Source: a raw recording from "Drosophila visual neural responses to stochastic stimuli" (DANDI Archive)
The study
The authors image neurons of the motion-detection circuit in the optic lobe of living fruit flies during visual stimulation. They alter ion channel expression in single cell types to ask how the timing of excitatory and inhibitory inputs affects the speed tuning of motion detection.

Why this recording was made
It is one of many, from a female control fly with no manipulation listed (Mi1_GC6f), for comparison with flies whose Mi1 channels were altered. Mi1 neurons, excitatory medulla inputs to the direction-selective T4 cells, carry GCaMP6f (brighter when calcium rises). One grey panel, two-photon, 930 nm excitation. The clip is an excerpt (raw frames 363-1142 of 11576), 0 to 59.69 s, 195 frames about 0.31 s apart, each averaging 4 raw frames, so faster changes are blurred. Times assume 13 Hz; a series header says 3 Hz, taken as an error. Contrast is fixed, with 1 px smoothing and 2x enlargement; scale and orientation are not recorded. Frames appear already motion-corrected, which can leave black margins and jumps; bleaching is uncorrected. Stimulus content and times are not stored; horizontal stripes or uniform flicker are probably stray stimulus light.

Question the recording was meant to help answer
How does calcium in unmanipulated Mi1 neurons change over time while the fly views visual stimuli?

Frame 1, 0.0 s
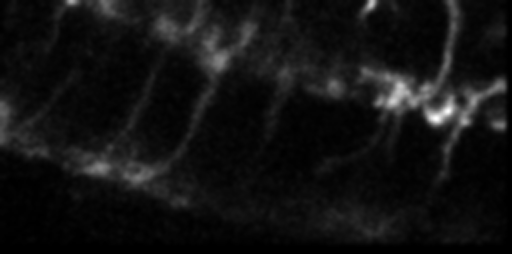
Mi1 neurons repeat once per column across the medulla, each sampling one point in the fly's visual space. Their neurites run through the layers, with arbors known from other work in M1, M5 and M9–M10. Here tufted arbors form an upper band, joined by thin neurites to a second band below. Because several neurites continue beyond the upper band, it is probably M5, and the lower band probably the M9–M10 terminals, though the orientation is unrecorded.

Mi1 is known to be an ON cell: brightening hyperpolarizes L1, reducing its glutamate release and lifting inhibition downstream. Blocking or losing the glutamate-gated chloride channel GluClα throughout the brain abolishes ON responses, but removing it from Mi1 alone does not, and GABA receptors also contribute, so the sign change is shared across the circuit (PMC6845231). Mi1 then depolarizes, calcium enters, and its cholinergic terminals excite T4 dendrites in M10 (PMC5435463). T4 compares this excitation with differently timed inputs from neighbouring columns, so the time course of Mi1 matters for speed tuning. This control fly shows that time course with normal channels.

At the start, GCaMP6f signal is uneven: one group of arbors and a curved varicosity in the upper band are much brighter than neighbouring columns, while most connecting neurites are dim. That could mean higher calcium there, but more indicator or better focus would look the same. Only changes over time can separate these.

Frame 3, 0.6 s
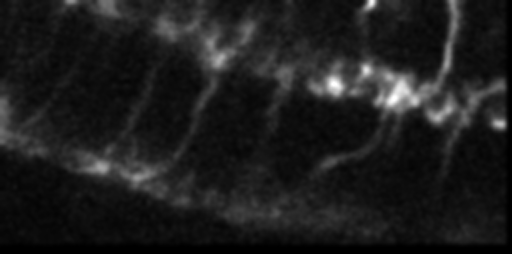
Neighbouring Mi1 columns now change calcium in opposite directions, just as a uniform glow appears over the whole field. The glow arises by 0.3 s and is also present below the lower band, where no neurites show, so it is probably stray stimulus light and suggests that the display has brightened. The curved varicosity, still bright at 0.3 s, loses almost half its GCaMP6f signal by 0.6 s, as does the descending neurite beside it. Over that same step, the arbors on the other side of the bright group double, along with a curving neurite that descends from the group. In the lower band, signal also strengthens toward where that neurite heads and fades farther along, suggesting that calcium in the terminals changes with the upper arbors.

The glow adds the same amount everywhere, so it cannot produce opposed changes, and bleaching cannot either; a slight tilt in focus is less easily excluded. So part of the initial unevenness was probably calcium. The light step probably depolarized some Mi1 cells, while the curved-varicosity side saw less light or was inhibited from its surround. Middle columns farther away rise more modestly, so the response is strongest beside the bright group.

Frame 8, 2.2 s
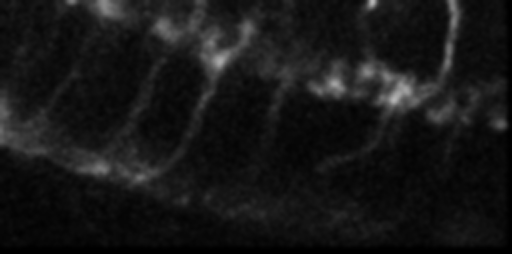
The Mi1 columns that had just brightened now lose calcium, so their response is transient. GCaMP6f signal in the bright group of upper arbors falls most steeply from 0.6 to 1.2 s, then more slowly, leaving the arbors still brighter than most neighbours at 2.2 s. The curved varicosity reaches its low level by 1.2 s and stays there, and the lower band beneath the bright group fades too, consistent with less calcium in terminals that supply T4.

The uniform glow that came on at 0.3 s lasts through this decline. If it is stray stimulus light, the display is still bright, so the Mi1 response has probably adapted or been curtailed by inhibition, with pumps and exchangers clearing the calcium; the indicator's own unbinding and the frame averaging would stretch the apparent decay. Bleaching is a poor explanation because the loss is fast at first and uneven between columns.

The Y-shaped arbor farther along and its descending neurite are brighter at 2.2 s, after dimming slightly earlier. This could be a new response, but the thick neurite entering the bright group also brightens while its arbors do not, so a focus shift is possible.

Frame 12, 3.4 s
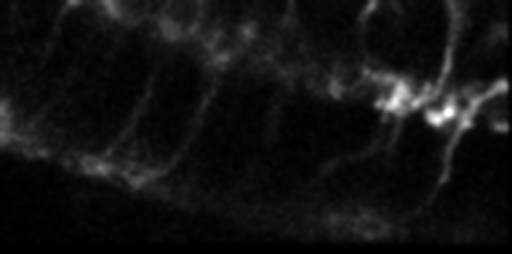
The Mi1 columns reverse their balance as the uniform glow ends. The glow vanishes between 2.2 and 2.5 s, having lasted about 2 s, probably because the stimulus display darkened. Beyond that general loss of light, GCaMP6f signal falls further by 2.8 s in the far-side arbors, the Y-shaped arbor and the lower band beneath them, as expected of ON cells losing their excitation.

The column with the curved varicosity does the opposite and regains calcium. Its signal recovers from 2.8 s, then climbs at each step to more than three times its low level by 3.4 s, as does the descending neurite beside it. The bright group's main arbors dim until 2.8 s and rise mainly from 3.1 to 3.4 s, so they lag slightly. The lower band near this neurite's end also strengthens, consistent with calcium rising in the terminals that supply T4. Light may have increased at this point in visual space, or inhibition from the brighter surround may have been lifted; the stepwise climb may also include the indicator's slow response.

Several neurites come into view or fade, so focus probably shifted too, but the varicosity keeps brightening after its outline is stable, favouring calcium. Its recovery also argues against bleaching for the earlier loss.

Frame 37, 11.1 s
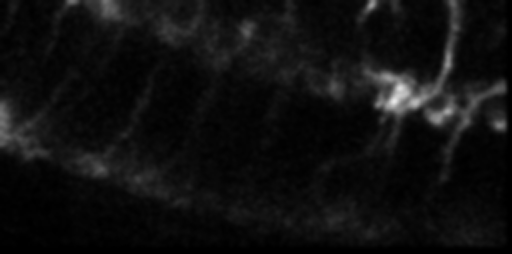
The Mi1 columns' calcium keeps fluctuating separately, with no ordered spread from column to column. In the column with the curved varicosity, the rise continues past 3.4 s to a peak at 4.0 s but is brief: GCaMP6f signal has lost about a third by 4.6 s, partly recovers at 5.8 s, then sinks to a low level by 11.1 s, with its descending neurite also dimmer. The neighbouring bright arbors instead peak at 9.8 s, when the varicosity stays well below its 4.0 s level, and fall back by 11.1 s. Each Mi1 cell is probably following light changes at its own point in space, with repeated calcium entry and clearance.

The thick neurite entering the bright group changes much less than these arbors at 9.8 s, so a simple focus shift explains that peak poorly. Focus does probably contribute elsewhere, as thin neurites come and go and most structures dip together at 8.9 s. The fainter middle columns and the terminals below them dim more gradually; lower calcium, focus drift or bleaching could each explain that.

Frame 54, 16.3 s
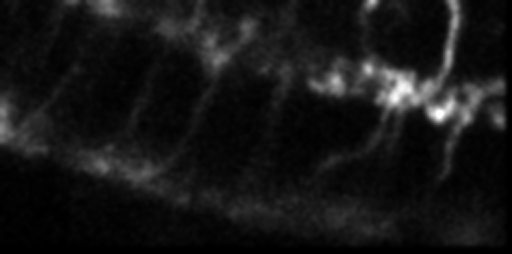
A rise in calcium sweeps across the Mi1 columns, from the middle toward the curved-varicosity side, in about 0.6 s. At 13.5 s, GCaMP6f signal peaks in the faint middle arbors and the lower-band terminals beneath them, while the curved varicosity is near its lowest. By 13.8 s the peak has moved to the far-side arbors of the bright group and the curving neurite. By 14.2 s a round varicosity beyond the curved one is bright, with the nearby terminals, and the middle has already faded. The upper arbors and the lower terminals shift together, so the wave probably reaches the outputs onto T4.

This order suggests that a bright edge or bar moved across visual space, exciting neighbouring ON cells in turn, although the stimulus is not recorded. A uniform gain in light or a focus change would not step from column to column in both layers.

Afterward, calcium is raised more broadly. The curved varicosity recovers mostly by 15.1 s and stays high at 16.3 s, while the far-side arbors and the Y-shaped arbor strengthen. The thick neurite brightens as well and new arbor detail appears, so a focus shift probably adds to this second, slower rise. These rebounds make bleaching a poor main explanation for the earlier dimming of the middle columns.

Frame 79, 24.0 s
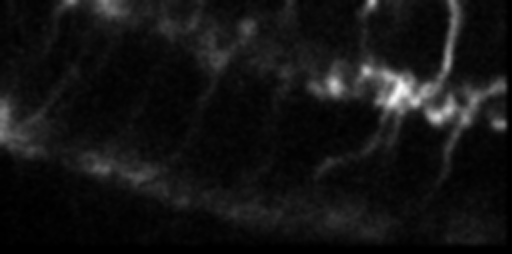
The Mi1 columns now fluctuate mostly together, without an ordered spread between them. In the column with the curved varicosity, GCaMP6f signal dips slightly at 17.5 s, peaks at 20.0 s, drops at 20.6 s, then recovers before falling again at 22.5–22.8 s. The far-side arbors, the Y-shaped arbor and the middle columns share much of this course. They dim after about 18 s, recover partly near 20 s, and reach a minimum at 22.8 s. All then rebound by 23.7 s, including the curved varicosity. Only in the last step, to 24.0 s, does the varicosity dip again while the far-side arbors hold.

Such shared dips could come from a wide change in light or in the animal's state. Focus is at least as likely: the thick neurite dims at 20.6 and 22.8 s too, and the second descending neurite sharpens at 17.5 and 22.8 s. The separate dip at 24.0 s lasts a single step, so it is weak evidence that this column follows its own light.

The terminals below the middle columns fade with their arbors and partly recover by 24.0 s. That paired rebound fits calcium rising again at the outputs onto T4 and argues against bleaching alone.

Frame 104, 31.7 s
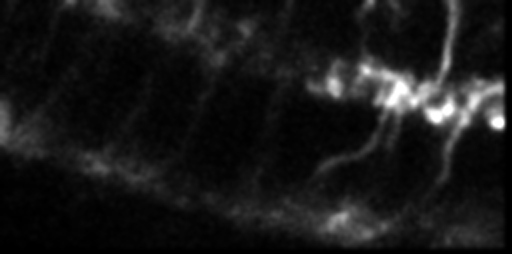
Calcium again sweeps across the Mi1 columns, this time away from the curved-varicosity side, and a new response then begins at that same end. At 24.6 s GCaMP6f signal jumps in the curved varicosity, in a round one beyond it and in the terminals on their side. By 24.9 s the peak is in the curving neurite and the central terminals; by 25.2 s it is in the middle columns, the Y-shaped arbor and the terminals beneath them, while both varicosities have dimmed. The crossing takes about 0.6 s, as at 13.5–14.2 s, but in the opposite direction, so a fixed wiring delay explains it poorly. A bright edge or bar moving across visual space is more likely. The middle columns fade by 26.5 s.

Calcium then rises broadly and mildly near 28 s. The round varicosity brightens at 31.4 s, and by 31.7 s it saturates, the curved one jumps and the terminals on their side brighten again. The middle columns stay dim, so local light probably increased at this end of the row only.

The thick neurite also brightens at 31.7 s, so focus may add something. Yet the adjacent descending neurite barely changes from 30.5 s, while varicosities and terminals brighten strongly. Calcium may rise more in these swellings than in the shaft.

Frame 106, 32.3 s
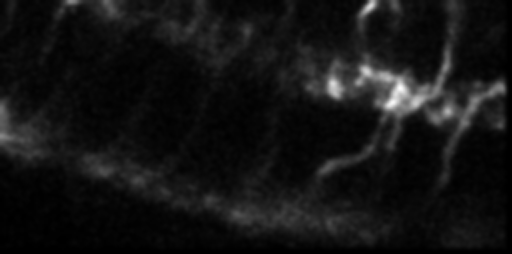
The calcium response leaves the curved-varicosity column and moves toward its neighbours. GCaMP6f signal in this varicosity and the neighbouring round one falls steeply by 32.0 s, then more by 32.3 s, and the lower-band terminals on their side fade with them, so the probable outputs onto T4 share the brief transient. Meanwhile the terminals nearer the centre more than double at 32.0 s, the curving neurite keeps brightening, and the far-side arbors of the bright group hold their high signal. The two limbs of the looped neurite above also brighten in order, the one nearer the varicosities at 32.0 s and the other at 32.3 s.

This ordered shift suggests that the light increment is moving across visual space, away from the curved-varicosity side. Behind it, the cells that responded first lose excitation or adapt, and pumps and exchangers clear the calcium.

The adjacent descending neurite loses about a third of its signal and the triangular arbor less, so the loss is greatest in the swellings. The thick neurite dims too, so focus probably adds to the drop, but a focus shift alone would not brighten the next terminals and neurites in turn.

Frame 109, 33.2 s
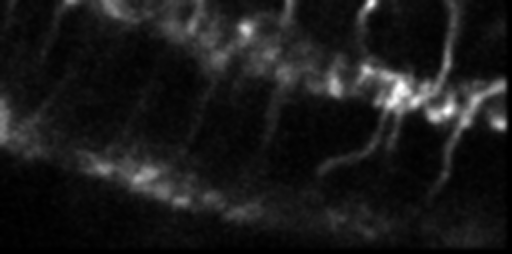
A wave of calcium entry continues across the middle Mi1 columns, reaching neighbours in sequence. It extends the shift that left the curved-varicosity side at 31.7–32.3 s. GCaMP6f signal rises by 32.6 s in the arbors beside the bright group. It then strengthens in columns farther from the group through 32.9 and 33.2 s, including a compact varicosity that brightens fourfold from 32.3 s, while the far-side arbors begin to fade. The lower-band peak moves in the same direction: the central terminals are brightest at 32.6 s, and those farther out at 33.2 s. Calcium therefore probably rises in turn at successive outputs onto T4.

This crossing follows the same direction as the one at 24.6–25.2 s but is slower, taking at least 1.5 s from the varicosities to the middle columns. A bright edge or bar moving more slowly would relieve adjacent ON cells of inhibition in this order. Spread between cells should not change speed so much, so it is less likely.

The curved varicosity has already regained calcium by 32.6 s and then holds, while the round one rises later. The bright group's main arbors change little, which argues against uniform stray light. A neurite above the upper band brightens with the middle columns, as it did at 25.2 s, so it probably carries the same calcium rise, though focus may add to it.

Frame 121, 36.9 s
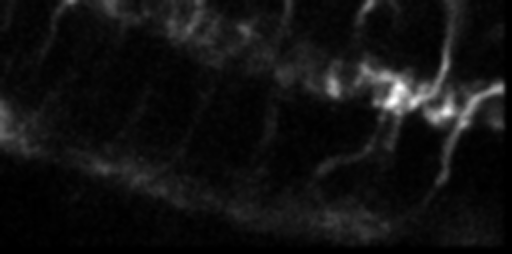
The calcium wave reaches its last columns here, and the middle Mi1 cells and their probable outputs onto T4 then clear it. The Y-shaped arbor peaks at 33.5 s, one step after the compact varicosity, completing a crossing of about 1.8 s from the curved-varicosity side. GCaMP6f signal in the middle arbors, the compact varicosity and the lower-band terminals falls most steeply by 33.8–34.5 s, then more slowly to 36.9 s, with a small rebound at 35.7 s. The bright group stays strong meanwhile, so bleaching or uniform stray light explains the early loss poorly. Probably the local brightening had passed or the response adapted, and pumps and exchangers removed the calcium.

The curved varicosity does not follow. Its calcium rises to a peak at 34.2–34.5 s, as the middle columns empty, and dims mainly by 36.3 s, so its column has a different time course, as it would if it views another point in space.

The round varicosity fades by 33.8 s, flickers, and partly returns at 36.3 s. It is faint when the lower descending neurite is in view (34.5, 35.1 and 36.9 s), so focus probably drives much of this slower change.

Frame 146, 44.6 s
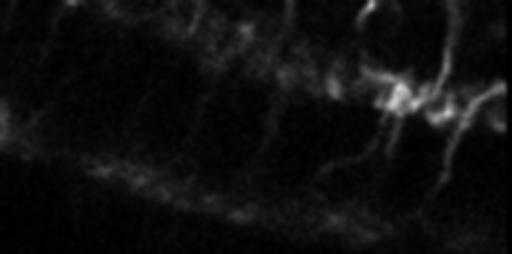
Calcium sweeps slowly across the Mi1 columns, now from the middle toward the curved-varicosity side. GCaMP6f signal rises at 40.9 s and peaks at 41.2 s in the Y-shaped arbor, the compact varicosity and the terminals below them. The central terminals peak at 41.8 s, and the far-side arbors and curving neurite at 42.2 s, when the first columns have already faded. The curved varicosity, low after a modest peak at 38.2 s, stays low until 42.8 s. At 43.1 s both it and the round varicosity jump, with terminals farther along the lower band on their side.

The crossing takes about 1.9 s, close to that of 31.7–33.5 s but in the reverse direction. A bright edge or bar travelling back across visual space would excite neighbouring ON cells in this order. Travel in both directions at a similar speed makes a one-way spread through the tissue unlikely.

The peak moves in the upper arbors and lower terminals together, and both varicosities keep their places, so calcium explains it better than focus.

Both varicosities and their terminals lose most of this signal by 43.7 s, so each column's response is brief. The bright group and thick neurite dim by 44.6 s, so focus or bleaching may contribute there.

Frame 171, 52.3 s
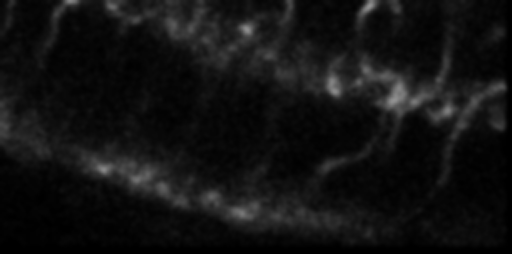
The middle Mi1 columns begin a new response while calcium is low on the curved-varicosity side. Before that, the varicosity side fluctuates weakly: GCaMP6f signal in the curved varicosity dips at 45.8 s, recovers at 47.1–48.6 s, when the round one also peaks, then sinks to a low level by 52.0–52.3 s. The middle columns stay dim until 51.1 s. The central lower-band terminals and the curving neurite start to rise at 51.7 s. By 52.3 s the compact varicosity, the arbors around it and those on the far side of the bright group have brightened, and the middle terminals have brightened strongly, so calcium probably rises at many outputs onto T4.

This resembles the start of the crossing at 40.9–41.2 s, when the middle columns rose first and the curved varicosity was quiet. Light probably increased across the points these columns view while staying low or decreasing beside them.

The thick neurite changes little over the last step, and the opposed signals argue against uniform stray light. Terminal spots look crisper, however, so focus may add to the rise. The bright group and thick neurite fade gradually through this interval, which could be lower calcium, focus drift or bleaching.

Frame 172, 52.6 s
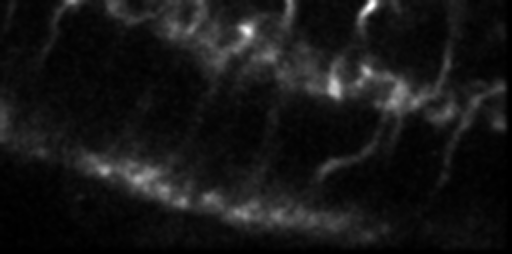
The middle Mi1 columns take in more calcium, extending the response that had appeared by 52.3 s. GCaMP6f signal almost doubles in the compact varicosity, and rises in the arbors around it, the Y-shaped arbor and the arbors on the far side of the bright group. Terminals strengthen along the whole middle stretch of the lower band and begin to brighten farther along, toward the curved-varicosity side, so calcium probably rises at more outputs onto T4. Faint neurites now show between the middle arbors and the lower band. Local brightening has probably reached, or is still acting at, the points these columns view, though GCaMP6f's own lag could also prolong the rise.

The triangular arbor in the bright group barely changes, and the curved varicosity and its descending neurite stay low or dim slightly, so the response remains local and uniform stray light is a poor explanation.

One limb of the upper looped neurite brightens while the other dims. These limbs have brightened before in step with the nearest columns, so this is probably part of the same response, although sharper arbor outlines show that focus may contribute. The newly visible middle neurites are therefore only modest evidence for calcium in the shafts.

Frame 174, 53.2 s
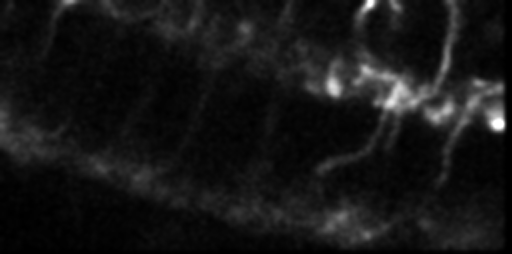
The calcium rise sweeps quickly from the middle Mi1 columns to the curved-varicosity side, about 0.6 s after its middle peak at 52.6 s. By 52.9 s, GCaMP6f signal falls in the compact varicosity, the arbors around it and the middle terminals. In that same step it peaks in the columns between, the far-side arbors of the bright group and the curving neurite. The round varicosity jumps to saturation, the curved one nearly doubles, and so do terminals farther along on their side, so calcium probably rises at these outputs onto T4. By 53.2 s the triangular arbor and both varicosities are brighter still, while the middle has faded further.

This is the direction of the 41.2–43.1 s crossing, but about three times faster and close to the speed at 13.5–14.2 s. A bright edge or bar moving faster across visual space would produce this order.

The middle columns fall while the far columns rise, so a general gain in signal is a poor explanation for the switch. At 53.2 s the thick and descending neurites brighten with the bright group, so focus may add to that later rise. The responding terminals already dim then, but the clipped round varicosity cannot show whether it follows.

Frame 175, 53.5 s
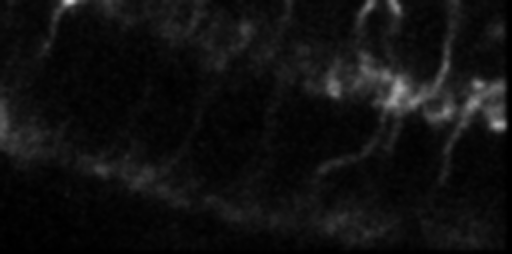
The Mi1 columns on the curved-varicosity side now clear the calcium they took in at 52.9–53.2 s, so this response is brief in both the upper swellings and the probable outputs onto T4. GCaMP6f signal in the round varicosity falls below saturation to about half, the curved varicosity loses about 40%, and the terminals on their side lose more than half. The terminals had begun to fall one step earlier. Light at these points in visual space probably decreased, or the moving pattern had passed, or the response adapted, leaving pumps and exchangers to remove the calcium. With this the sweep has left every column in view.

The loss is not confined to these structures. The adjacent descending neurite dims by about a quarter, the triangular arbor by a third, and the thick neurite and the last of the middle terminals' signal fall too. A general component such as a focus shift therefore contributes, and a distant neurite sharpens in the same step. The larger fall in varicosities and their terminals, after a rise they shared, is the better evidence for calcium. Bleaching would not remove so much in one step.

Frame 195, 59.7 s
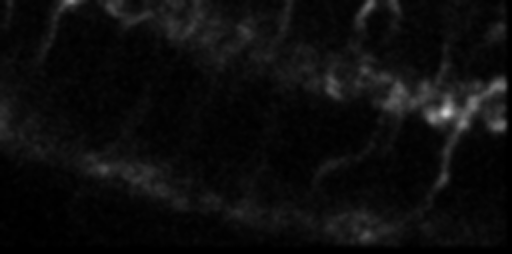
The curved-varicosity column takes in calcium again and then fluctuates, while the bright group beside it drifts lower, so the two differ to the end. GCaMP6f signal in the curved varicosity recovers by 54.2 s, peaks at 56.6 and 58.5 s with dips at 56.3, 57.5 and 59.4 s, and is rising again at 59.7 s, mainly at one end. Light may have increased repeatedly at its point in visual space. The descending neurite beside it follows much of this course, so shared calcium or shared focus could each contribute. No sweep crosses the row in this interval. The middle arbors and terminals have only a weak, earlier rise: they brighten by 54.5–55.7 s, fade by 57.5 s, and the terminals partly recover by 59.7 s.

The descending neurite can be followed into the lower band, where a terminal spot brightens at 59.7 s. This supports the inferred link to outputs onto T4, although focus clearly helps reveal it.

The triangular arbor and curving neurite fade gradually, and the thick neurite is faint by the end. Lower calcium, focus drift and bleaching could all contribute, but the varicosity's rebounds fit poorly with bleaching alone.

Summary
Mi1 neurons repeat once per column. From other work, brightening reduces L1's glutamate release and lifts inhibition through GluClα, with GABA also contributing (PMC6845231); calcium enters, and Mi1 terminals excite T4 dendrites. Here, upper arbors, probably M5, connect by thin neurites to a lower band, probably the M9–M10 outputs.

A uniform glow, probably stray stimulus light, was on from about 0.3 to 2.3 s. As it began, some arbors brightened briefly while the curved varicosity faded; after it ended, those arbors dimmed and the varicosity recovered by 3.4–4.0 s. Calcium then swept across the row five times, column by column, in upper arbors and lower terminals together. The sweep ran from the middle toward the curved varicosity at 13.5–14.2 s (fast), back at 24.6–25.2 s (fast) and at 31.7–33.5 s (slow), then toward the varicosity again at 41.2–43.1 s (slow) and 52.6–53.2 s (fast). Fast crossings took about 0.6 s, slow ones about 1.8–1.9 s. Most likely a bright edge or bar moved across visual space in both directions at two speeds. Between sweeps, columns fluctuated more weakly, often together. Late in the movie the bright group and its thick neurite faded, from calcium decline, focus drift, bleaching or a mixture.

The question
The movie answers this partly. Calcium in these unmanipulated Mi1 neurons rises in brief transients that pass from column to column. Each column typically rises and falls within about 0.3 to 1 s as a sweep passes, and the terminals peak within about one frame of the arbors above them. Reversal of the order, repetition, and agreement between the two layers make focus, bleaching or uniform stray light poor explanations for the sweeps. The slower and shared fluctuations, such as those at 17–24 s, are much less secure.

Stimulus times and content are missing, so latency and response filters cannot be measured, and the link to moving light remains inferred. Frame averaging and GCaMP6f kinetics blur timing, the brightest varicosity clips, focus shifts affect amplitudes, and comparison with altered channels needs other recordings.

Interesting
1. Five sweeps crossed the columns, about 7 to 11 s apart, in both directions and at two speeds differing about threefold. A moving stimulus is the simplest cause; a spread between cells should not reverse and keep two speeds. Confidence in the order is high, in its cause moderate. Logged stimuli with bright edges of set speed and direction, plus darkness, would test it, and would show whether transient width in one column scales with edge speed.

2. The curved-varicosity column was low just before sweeps reached it from the middle (13.5, 42.5 and 52.6 s), and it fell at 0.6 s while neighbours rose. This could be a dark flank of the stimulus or inhibition from the surround. Confidence is moderate to low, because focus also varied. Map receptive fields, then stimulate neighbouring points alone and see whether this column falls below baseline, with and without candidate inhibitory inputs silenced.

3. Varicosities and terminals changed more than the adjoining neurite (30.5–32.3 and 53.2–53.5 s). Calcium channels may be concentrated in swellings, so calcium is handled locally. Confidence is low to moderate, because the neurite changed too, and focus shifts and thin shafts could mimic this. Fast volumetric imaging with a calcium-insensitive red reference, plus tagged endogenous channels, would test it.

